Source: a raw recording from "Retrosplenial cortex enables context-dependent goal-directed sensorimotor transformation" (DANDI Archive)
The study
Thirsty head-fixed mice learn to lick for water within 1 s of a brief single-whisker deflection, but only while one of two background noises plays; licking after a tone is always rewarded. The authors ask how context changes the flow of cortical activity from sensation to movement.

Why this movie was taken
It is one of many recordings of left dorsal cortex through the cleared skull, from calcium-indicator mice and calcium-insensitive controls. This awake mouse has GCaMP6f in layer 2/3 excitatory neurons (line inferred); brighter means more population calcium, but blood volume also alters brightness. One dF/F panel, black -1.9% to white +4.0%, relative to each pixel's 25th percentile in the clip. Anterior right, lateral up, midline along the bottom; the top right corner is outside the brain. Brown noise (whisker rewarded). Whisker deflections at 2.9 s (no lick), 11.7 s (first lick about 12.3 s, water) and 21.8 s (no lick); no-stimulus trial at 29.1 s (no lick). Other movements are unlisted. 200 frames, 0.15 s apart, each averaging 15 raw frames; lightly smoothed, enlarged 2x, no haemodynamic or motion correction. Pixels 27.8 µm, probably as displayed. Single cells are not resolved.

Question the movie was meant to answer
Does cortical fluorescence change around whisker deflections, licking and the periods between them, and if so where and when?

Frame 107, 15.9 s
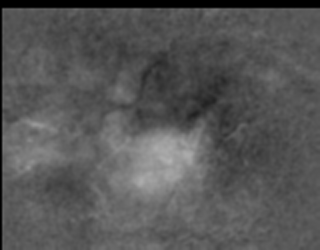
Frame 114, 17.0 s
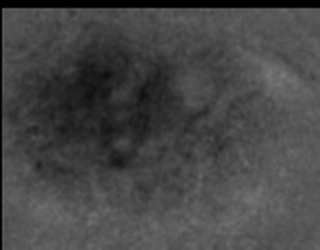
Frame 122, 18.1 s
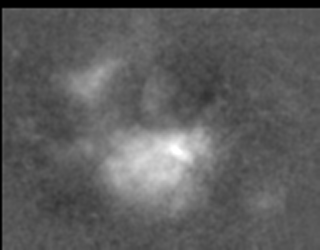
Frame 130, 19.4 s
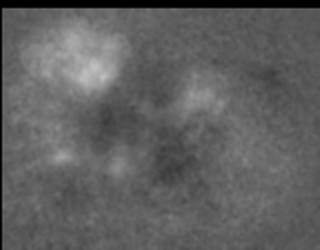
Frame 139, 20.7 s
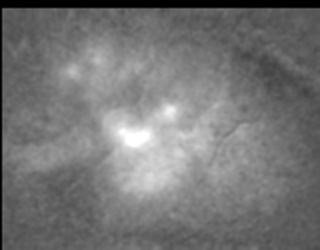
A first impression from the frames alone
A suppression covers lateral, central and visual cortex, contracts into visual cortex and ends almost at once. Frames: at 17.0 s a smooth darkening spans lateral, central and visual cortex. By 17.9 s it is concentrated in visual cortex while lateral and central foci return, and visual cortex is near baseline by 18.1 s. It lacks the branching vessels of the post-lick dip and does not lie over the patch active just before. The notes report that local visual changes of this speed exceed those in calcium-insensitive mice. Inference: a regional pause in layer 2/3 firing that moves across areas in an awake mouse, like a local down-state or an arousal-linked inhibition.

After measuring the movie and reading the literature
Brief dimming that lingers in visual cortex
In an awake mouse, calcium-indicator light dipped for about a second over much of the cortex and recovered last, abruptly, in the visual area; this is most likely a brief local lull in activity of a kind already known, but blood flow was not ruled out.

What cannot be tested comes first: there is no blood-volume, spiking, pupil or face signal, so the cause of this dip stays open.

What is seen. Between 16.8 and 18.3 s, with no listed stimulus or lick, cortical fluorescence dipped. The dark area grew from nothing to 35% of the field in two frames and was gone at f122, while light outside the brain stayed flat. Visual cortex reached -1.66%, its clip minimum, then rose 1.37% in one frame. The first reader's shape needs correcting. The fall began nearly together over most areas, was interrupted at f116 by a posterior rebound, then returned at the back. Lateral and central areas recovered at f119, visual cortex at f122. Nothing is shown to travel at onset, and visual cortex had been raised until 16.4 s.

How often. Posterior dimming while the rest of cortex is not low occurs 6 times in 4 of 4 GCaMP movies (3 mice) and never in 2 of 2 GFP movies. This supports a calcium origin for such local dimmings, weakly, given 60 s of control and thresholds set afterwards. The event itself fails that test because other cortex was low too. Its full sequence, broad then visual last, is clean in 1 of 8 broad GCaMP dips that reached visual cortex.

Against a neural reading. GFP mouse PB193 shows smooth, branch-free dimmings that recover as fast. The event's net local recovery (0.93) is matched by post-lick recoveries in the same mouse (0.89, 1.08) and barely exceeds the best GFP rise (0.72). Its first phase resembles the post-lick blood map (r 0.42). A tissue shift precedes the last step. A first automatic count did not separate GCaMP from GFP.

For it. The late footprint inverts visual activations and recurs at f177-183; vessels are absent; the reversal at f116-118 is confined to the back; visual signal independent of the front varies more in GCaMP than in GFP. I put a mainly calcium origin of the visual part at about 65% (inference). Down-state, inhibition and arousal are untested.

Processing. The 0.15 s averages cannot create a five-frame visual dip but hide onset order within a bin. The per-pixel 25th percentile sets the zero, so 'below baseline' means less than usual in this excerpt, not silence. Uncorrected motion could shape the last step.

Local deactivation in quiet wakefulness is known (PMC6331430). The source passages read do not treat such events. Only the visual-last ending is left as new, on one event.

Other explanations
1. Haemodynamic dip after sustained visual activation and licking: about 22% as main cause, and a likely contributor to the broad first phase. For: raised visual signal for 4 s before; r +0.42 with the post-lick map at f115; GFP mice show 1-2% dips with fast ends; comparable local recovery speed at f99. Against: no vessels, posterior-only reversal at f116-118, footprint opposite to that map by f120-121.
2. Movement or illumination artefact: about 13%. For: shift at f121 just before the final step; bright skull-edge stripe f110-120; part of the final rise is shared by the front (+0.31 from f121 to f122). Against: outside ROI flat; smooth areal difference maps at f114-118; texture near its median.
Subsets of the calcium account, neither testable here:
3. Local down-state or OFF period, about 12%. For: two strokes 0.45 s apart, abrupt end. Against: no spikes or LFP, 0.15 s bins; depth is an extreme of graded fluctuations.
4. Movement- or arousal-linked suppression of visual cortex, about 12%. For: neighbours brighten while visual stays dark (f119-121; RD048 f151-154). Against: no consistent visual dip over 12 other central-patch onsets.

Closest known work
Nearest opened: PMC6331430 (passages), a review stating that in awake rodents cortical activation or deactivation can occur locally, especially in quiet wakefulness, V1 being in a low-frequency state while wS1 is activated and vice versa, with visual, auditory and parietal areas co-varying. Same: local posterior deactivation while awake. Differs: LFP states, not one calcium dip. Left as new: only the staggered, visual-last ending, from one clean event.
PMC6510533 (opened in passages): ongoing fluctuations, voltage and calcium, local to visual areas and larger than evoked responses. Differs: bilateral statistics; pauses not singled out in the passages read.
PMC7142160 (opened in passages): L2/3 GCaMP6f, whisker task, posterior association areas suppressed. Differs: trial-averaged, cue-locked.
PMC12119086 (opened in passages): GFP in mouse cortex changes by about 1% with locomotion; supports the haemodynamic rival.
PMC8285666 (not opened, abstract): transient suppression of orofacial cortex in a whisker-lick task; different area.
PMC9722264 (not opened, abstract): bursts alternating with silent periods, dependent on sedation or vigilance.

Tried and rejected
Vessel absence as proof: rejected; GFP dimmings in PB193 also have low texture (0.66-0.8). Speed as proof: rejected; GFP regions recover up to 2% in two frames. Automatic count of rapid pauses: does not separate GCaMP from GFP. Travelling dip: rejected; onsets nearly together, endings staggered, although minimum time correlates with x (-0.77). Locking to central bursts: no consistent visual dip. Staggered release as a repeating feature: 14 broad GCaMP dips, 8 reaching -0.5 or lower in visual cortex, visual at least 3 frames later than S1/S2 in this event and in RD039 f170-189, a merged interval with movement texture, not counted; in 0 of 7 GFP dips. RD056b f179-192 (visual only -0.22) and PB193 f68-70 (-0.19) also ended later in visual cortex but were too shallow; the latter is GFP and counts against specificity. RD056b's local dimmings at f107-112 and f143-146 were seen by eye; only f108-109 passes the test. PB192 dark areas at f24-28 and f93-96 are field-edge shadows with motion. The motion score comes from lick frames of the same clip and is only a proxy. Thresholds in a check were chosen after seeing the movies.

